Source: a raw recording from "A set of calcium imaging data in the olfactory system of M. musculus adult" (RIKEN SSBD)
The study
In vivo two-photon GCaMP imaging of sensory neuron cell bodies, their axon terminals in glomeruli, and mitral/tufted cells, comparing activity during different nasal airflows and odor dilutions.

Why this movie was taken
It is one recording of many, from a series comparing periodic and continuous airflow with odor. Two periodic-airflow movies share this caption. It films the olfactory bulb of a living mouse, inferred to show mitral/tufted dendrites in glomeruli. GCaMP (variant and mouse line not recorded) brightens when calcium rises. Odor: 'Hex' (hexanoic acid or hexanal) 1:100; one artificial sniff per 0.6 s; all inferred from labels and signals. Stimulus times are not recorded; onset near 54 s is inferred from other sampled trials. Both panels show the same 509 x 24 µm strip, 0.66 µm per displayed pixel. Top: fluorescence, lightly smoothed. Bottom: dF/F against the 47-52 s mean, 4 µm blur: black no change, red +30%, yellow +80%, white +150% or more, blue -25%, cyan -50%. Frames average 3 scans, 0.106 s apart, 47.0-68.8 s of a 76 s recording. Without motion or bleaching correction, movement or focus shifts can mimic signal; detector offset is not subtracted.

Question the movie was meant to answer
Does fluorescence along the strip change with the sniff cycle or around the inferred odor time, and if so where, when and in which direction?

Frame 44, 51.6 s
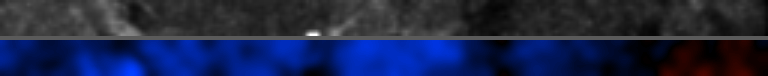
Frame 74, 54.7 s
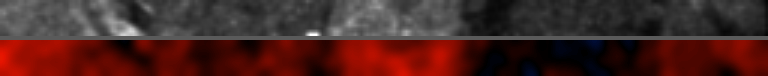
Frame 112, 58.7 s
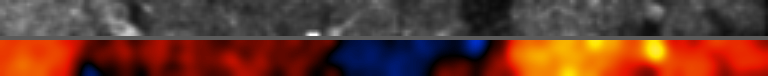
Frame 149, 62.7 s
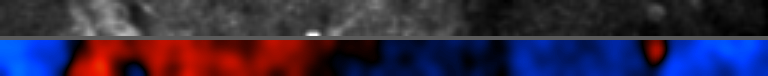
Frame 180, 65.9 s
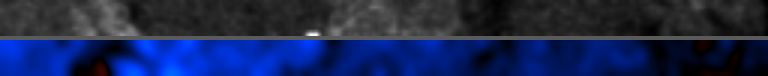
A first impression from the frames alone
A small island inside the airflow patch follows the odor zone instead of its own patch. Seen: at 55.7-56.9 s this corner is already raised while the rest of the patch is at or below average. By 60.0-60.7 s it is a compact spot near 70-80% while the patch is near 35-45%, and a raised band links it toward the odor zone. A bright grain appears there in raw fluorescence during odor. The notes treat the patch as one unit. Inference: a dendrite or juxtaglomerular cell of the recruited glomerulus may cross the border, or an interglomerular cell (for example a short-axon or external tufted cell) may be driven by the strong zone beside a differently tuned glomerulus.

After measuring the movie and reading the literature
Odor hot spot at a glomerulus border
In one mouse olfactory bulb field, a spot about 10 micrometres across at the edge of an airflow-driven patch brightened about twice as much with odor as the rest of that patch in 2 of 2 trials with pulsed airflow and in 0 of 2 with steady airflow, but it kept the patch's own rhythm, so it does not show a cell linking two glomeruli.

What cannot be tested comes first. Nothing here traces the structure: no z-stack, no sparse label, and the lower edge of the strip cuts the spot. Its cause is open.

The strip crosses several patches of olfactory bulb neuropil. One bright patch pulses with artificial airflow before odor; across a dark gap lies a zone that barely pulses with air but responds strongly to odor. The first reader saw a corner of the patch follow that zone instead of its own patch.

The corner is real. In 2 of 2 periodic trials it rises about twice as much as row-matched patch (0.58 vs 0.22; 0.74 vs 0.35), with excess in 9 of 9 time blocks of each. In 2 of 2 continuous-airflow trials it roughly matches the patch. Its extra light is a local peak in absolute terms, beyond a darker gap. Shifts are at most a tenth of a pixel.

But the spot does not abandon its patch. Before and after odor it has the patch's airflow rhythm at full size, about three times the zone's. It behaves as patch plus an added odor component. The zone is the best added term over the whole trace, better than a plain odor step, in both periodic trials. Within odor alone, the far-left region ties with it in this movie, and beats it with another choice of references. So following the zone in particular is not established. The right column of the patch is the most odor-responsive in all 4 movies, so part of the excess is a gradient within the patch.

The bridge is weak. A thin line is visible in the gap, but its signal adds almost nothing to the fit within odor. 'Deep' has no support in the metadata.

Could processing make it? Frames average 3 scans, about 6 per sniff, which blunts peaks but cannot create a place-specific excess. Light smoothing and the 4 um blur widen the spot and shade the gap. Dividing by baseline inflates the dim gap band, but not the spot, which has higher absolute change than its surroundings. A single optical plane mixes structures above and below within its thickness; that could produce the combined trace and remains the main concern. Baseline images differ between airflow conditions, so a small focus change could explain the absence with continuous airflow.

I favour a border where another odor-driven structure overlaps patch neuropil; a patch-owned element with stronger odor gain is the main rival. The nearest opened paper, PMC3578271, describes juxtaglomerular cells hugging responding glomeruli; unequal sister tufted cells are also known (PMC6597857). What remains is one spot in one field. No source text was available, and the parent paper was not found.

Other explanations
(a) A patch-owned element with stronger odor gain, such as a sister tufted/mitral dendrite, about 30%. For: full patch rhythm outside odor; equals the patch in 2 of 2 continuous trials; right column of the patch most responsive in 4 of 4 movies. Against: a static quadratic of the patch leaves R2 0.919 vs 0.974 with zone (Hex_39 0.950 vs 0.982). An odor-dependent gain change was not tested and stays open.
(b) Interglomerular cell or dendrite serving two glomeruli, about 5%. For: both components in one spot. Against: nothing traced, gap process does not match within odor, and overlap gives the same trace.
(c) Out-of-focus light from the odor zone alone, about 5%. For: graded zone weight in the lower gap. Against: separate absolute peak beyond the dark gap and a sharp grain. Another bright source above or below the plane is not excluded.
(d) Processing or motion artefact, about 5%. Against: shifts at most 0.1 px, repeat in 2 of 2 periodic trials; the spot is seen in rows 9 and 11 separately, dF/F 0.51 and 0.62. A small focus difference between periodic and continuous trials is possible, as baseline images differ.

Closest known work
Nearest opened: PMC3578271 (passages). Odor-responsive juxtaglomerular cells cluster, about 80% within 20 um of the border of the responding glomerulus; 8.5% of activated cells lie within 20 um of inhibited glomeruli. Same: an odor-driven element beside a differently responding glomerulus. Differs: dye-loaded somata, while here the structure is unidentified and has the patch's airflow rhythm. Left as new: only this one mixed airflow/odor spot and its dependence on pulsed airflow.
PMC6597857 (passages): artificial inhalation and GCaMP; sister tufted cells of one glomerulus differ in timing. Same: non-uniformity within a module. Differs: somata.
PMC7756102 (passages): over 10% of labelled mitral cells at P14 have two dendrites to different glomeruli; authors know of none described in mature mammals.
PMC6325062 (passages): mature mitral cells keep one primary dendrite in one glomerulus.
PMC5247448 (passages): periglomerular cells reach one or at most two glomeruli; clasping short-axon cells extend around several.
PMC4219419 (passages): neighbouring glomeruli often have diverse odor profiles.
PMC11908152 (passages): different response types among mitral/tufted glomeruli; epifluorescence mixes neighbours.
PMC7304284, PMC6565375 (abstracts only): short-axon cells form interglomerular links.
PMC6096045 (opened, no passage matched).

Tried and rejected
Drift or the grain sliding in from the edge: rejected. Different sniff phase: rejected, since the excess is present at high and low airflow signal and in 9 of 9 time blocks in each periodic trial. Static nonlinear patch gain alone: worse fit. First regression gave zone weight about 1.2 in absolute units but zone and patch correlate 0.97 there; not relied on. Exclusive match to the odor zone: not established. Phase lead of 10-15 degrees: partly raster order, as other bottom rows lead by 4-9 degrees; not used. My inference that the gap process belongs to the odor zone rests on matching changes in resting brightness between conditions, but its odor dF/F is near zero in continuous trials (0.06, 0.15) where the zone rises about 1.0, so it is kept only as a possibility.

